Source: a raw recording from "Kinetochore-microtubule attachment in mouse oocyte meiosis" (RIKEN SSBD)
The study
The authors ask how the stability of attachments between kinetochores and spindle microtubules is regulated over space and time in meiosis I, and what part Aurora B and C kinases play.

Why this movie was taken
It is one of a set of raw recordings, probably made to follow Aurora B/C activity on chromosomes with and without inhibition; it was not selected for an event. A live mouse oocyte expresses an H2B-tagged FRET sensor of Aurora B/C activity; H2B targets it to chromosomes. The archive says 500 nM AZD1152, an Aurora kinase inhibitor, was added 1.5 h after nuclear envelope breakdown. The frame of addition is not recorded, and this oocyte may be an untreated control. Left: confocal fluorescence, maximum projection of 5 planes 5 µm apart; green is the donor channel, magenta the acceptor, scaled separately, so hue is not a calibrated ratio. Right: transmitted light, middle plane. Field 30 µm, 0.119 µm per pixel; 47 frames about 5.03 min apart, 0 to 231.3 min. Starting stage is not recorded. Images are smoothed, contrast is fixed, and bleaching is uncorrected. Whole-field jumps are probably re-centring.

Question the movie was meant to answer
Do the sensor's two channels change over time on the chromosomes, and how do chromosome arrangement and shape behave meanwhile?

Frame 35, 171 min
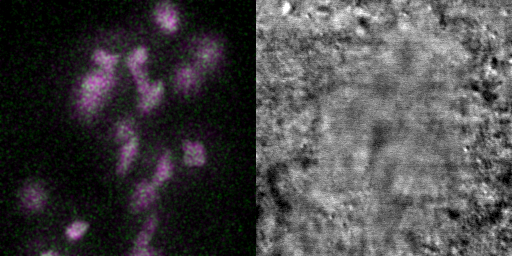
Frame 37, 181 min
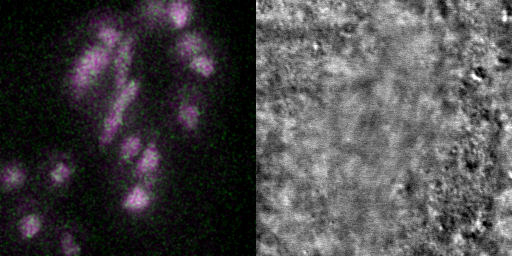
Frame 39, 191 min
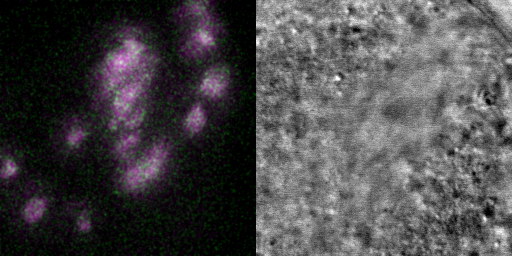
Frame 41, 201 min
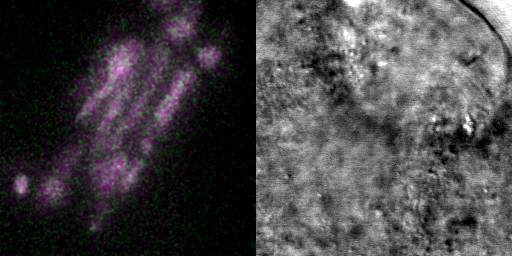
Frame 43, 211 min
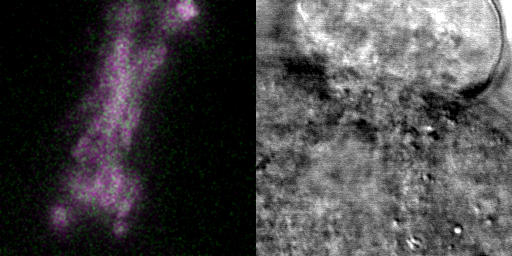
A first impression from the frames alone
Probable anaphase starts from scattered chromosomes, with no plate. Seen: no equatorial plate forms. An irregular band at 161 min opens by 171 min. Central chromatin then forms a rod and a column, and combs into near-parallel strands at 196-201 min as a surface bulge appears. Known: in mouse oocytes anaphase I normally follows bipolar attachment and checkpoint silencing, and Aurora inhibition can override the checkpoint (PMC3937256). Inference: APC/C may have been activated while several bivalents were off the equator. Onset may also be early, but the starting stage is not recorded and neither is treatment.

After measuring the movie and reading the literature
Oocyte starts dividing with chromosomes still scattered
In this mouse egg cell, and more mildly in two of three sister recordings, some chromosomes still lay apart from the main group shortly before the chromosomes were pulled into strands and division began; published work describes this after blocking Aurora B and C kinases, but whether this cell received the drug is not recorded.

Two tests decide least in favour of the finding. The cause cannot be tested, because no file states the treatment and there is no securin, cyclin B, Mad2, kinetochore or spindle label. And the simplest plate test does not separate the oocytes: on its narrowest axis L10 spans 12-14 µm in frames 33-39, close to the 11-12 µm of L6, which never divides. An earlier draft gave 22 µm on every axis; that was a misreading of a check and is withdrawn.

What is seen in L10, one oocyte, is clear. Separate chromosome bodies lie over most of the field until 191 min, strands appear at 196-201 min, a bulge is visible at 201 min, and chromatin is drawn through a waist and remains continuous at 231 min. Three measures support unaligned chromosomes. Detached bodies hold 32-58% of the signal in frames 33-39, against 0-3% in L6 frames 37-47. The cloud is narrowest across the future strand axis, where a plate would be narrowest along it. A synthetic plate measures 2.9 µm edge-on and 7.7 µm face-on, narrower than L10. Against this, frames 28-32 form a band as narrow as L6, with some bodies cut off by the field edge, and no movie supplies a real plate as a control.

Strands and a waist, bridge or threaded lump occur in 3 of 4 oocytes: L10, L26 and L19. Strong scatter occurs in 1 of 4. L26 and L19 keep 8-17% and 14-16% of signal in detached bodies just before stretching, but gather a compact mass first. Projection of five planes 5 µm apart could hide a tilted plate in those two; it is an unlikely source of L10's scatter, and cannot make strands and a waist.

The likeliest cause is the Aurora B/C inhibitor named in the archive. Its published effect in mouse oocytes is misalignment, a bypassed checkpoint and abortive division; the nearest paper opened is PMC3937256, with PMC4534787 and PMC4614028 in agreement. The sensor gives mixed support. Acceptor/donor rises from 0.75 to 1.35 in L10, where donor loss could contribute, but is nearly flat in the two other dividing oocytes and in L6.

Anaphase in L10 is a strong inference. Drug treatment, checkpoint bypass and early onset are untested. The apparent stretching before the bulge is by eye only, in one oocyte. The source paper could not be read beyond its abstract. Nothing beyond a known effect is shown.

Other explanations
1. Untreated oocytes with error-prone division from light or sensor expression. For: no treatment label, flat ratios in L26 and L19. Against: scatter of much of the set in L10. About 0.2.
2. A plate tilted or hidden by the projection, or lost at the field edge. For: 5 planes 5 µm apart; the band of frames 28-32; compact masses in L26 and L19. Against in L10: even a face-on synthetic plate is narrower (7.7 µm) than frames 33-39 (12-14 µm), and many bodies are detached. The synthetic radius of 6 µm is my choice. About 0.08 for L10; open for L26 and L19.
3. Over-stable attachments stretch the chromosomes without anaphase. For: the rod at frame 37, by eye. Against: the coherence is not above L6's maximum, and bulge and waist follow. About 0.05.
4. Drift, focus or display artefact. L19 frames 27, 34 and 46 are off target or out of focus; L10 is continuous. About 0.02.

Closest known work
Nearest: PMC3937256 (opened). Dominant-negative AURKC in mouse oocytes gives misaligned univalents, homologue separation, and polar bodies that start and retract; it calls this identical to high-dose ZM447439 or AZD1152, and says 10 µM ZM447439 bypasses the checkpoint. Same: misalignment, then division. Differs: no H2B FRET sensor; the passages read do not describe strands. Left as new: only this time course in a sensor oocyte, with treatment unknown.
PMC4534787 (opened): review listing misalignment, premature segregation and failed cytokinesis after AURKC kinase-dead expression, partly copied by both inhibitors.
PMC4614028 (opened): Zwint-1 knockdown filmed with H2B-mCherry, premature polar body with misaligned, lagging chromosomes; uses MG132 to prevent premature extrusion by ZM447439. Differs: another protein.
PMC11461192 (opened): polar bodies despite severe misalignment without Aurora A and B.
PMC12056248 (opened): cites premature anaphase I in Hec1 phosphosite-mutant oocytes.
PMC5665484 (opened): ZM447439 removes Mad1 from oocyte kinetochores within minutes.
PMC7363986 (opened): summary of Yoshida et al.
PMC2995614 (not available).

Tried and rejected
- 'At least 22 µm on every axis': my own error, withdrawn.
- Narrowest span as a test between movies: L10 12-14 µm overlaps L6, L26 and L19.
- Fraction more than 4 µm off the median on the best axis: L10 32-40% in the frames sampled, L6 25-31%; L26 and L19 fall to 16-25% and 9-23% in frames 37-40, below L6.
- Texture direction as proof of a column along the spindle: already present in earlier frames.
- Acceptor/donor ratio as a treatment label: rises only in L10; scaled separately per movie.
- Polar-body retraction in L10: the bulge leaves the field in frames 45-47.
- Early onset: starting stage is not recorded, so not tested.
- Detached-body counts depend on one threshold and on overlap in projection; they are a ranking, not chromosome counts.

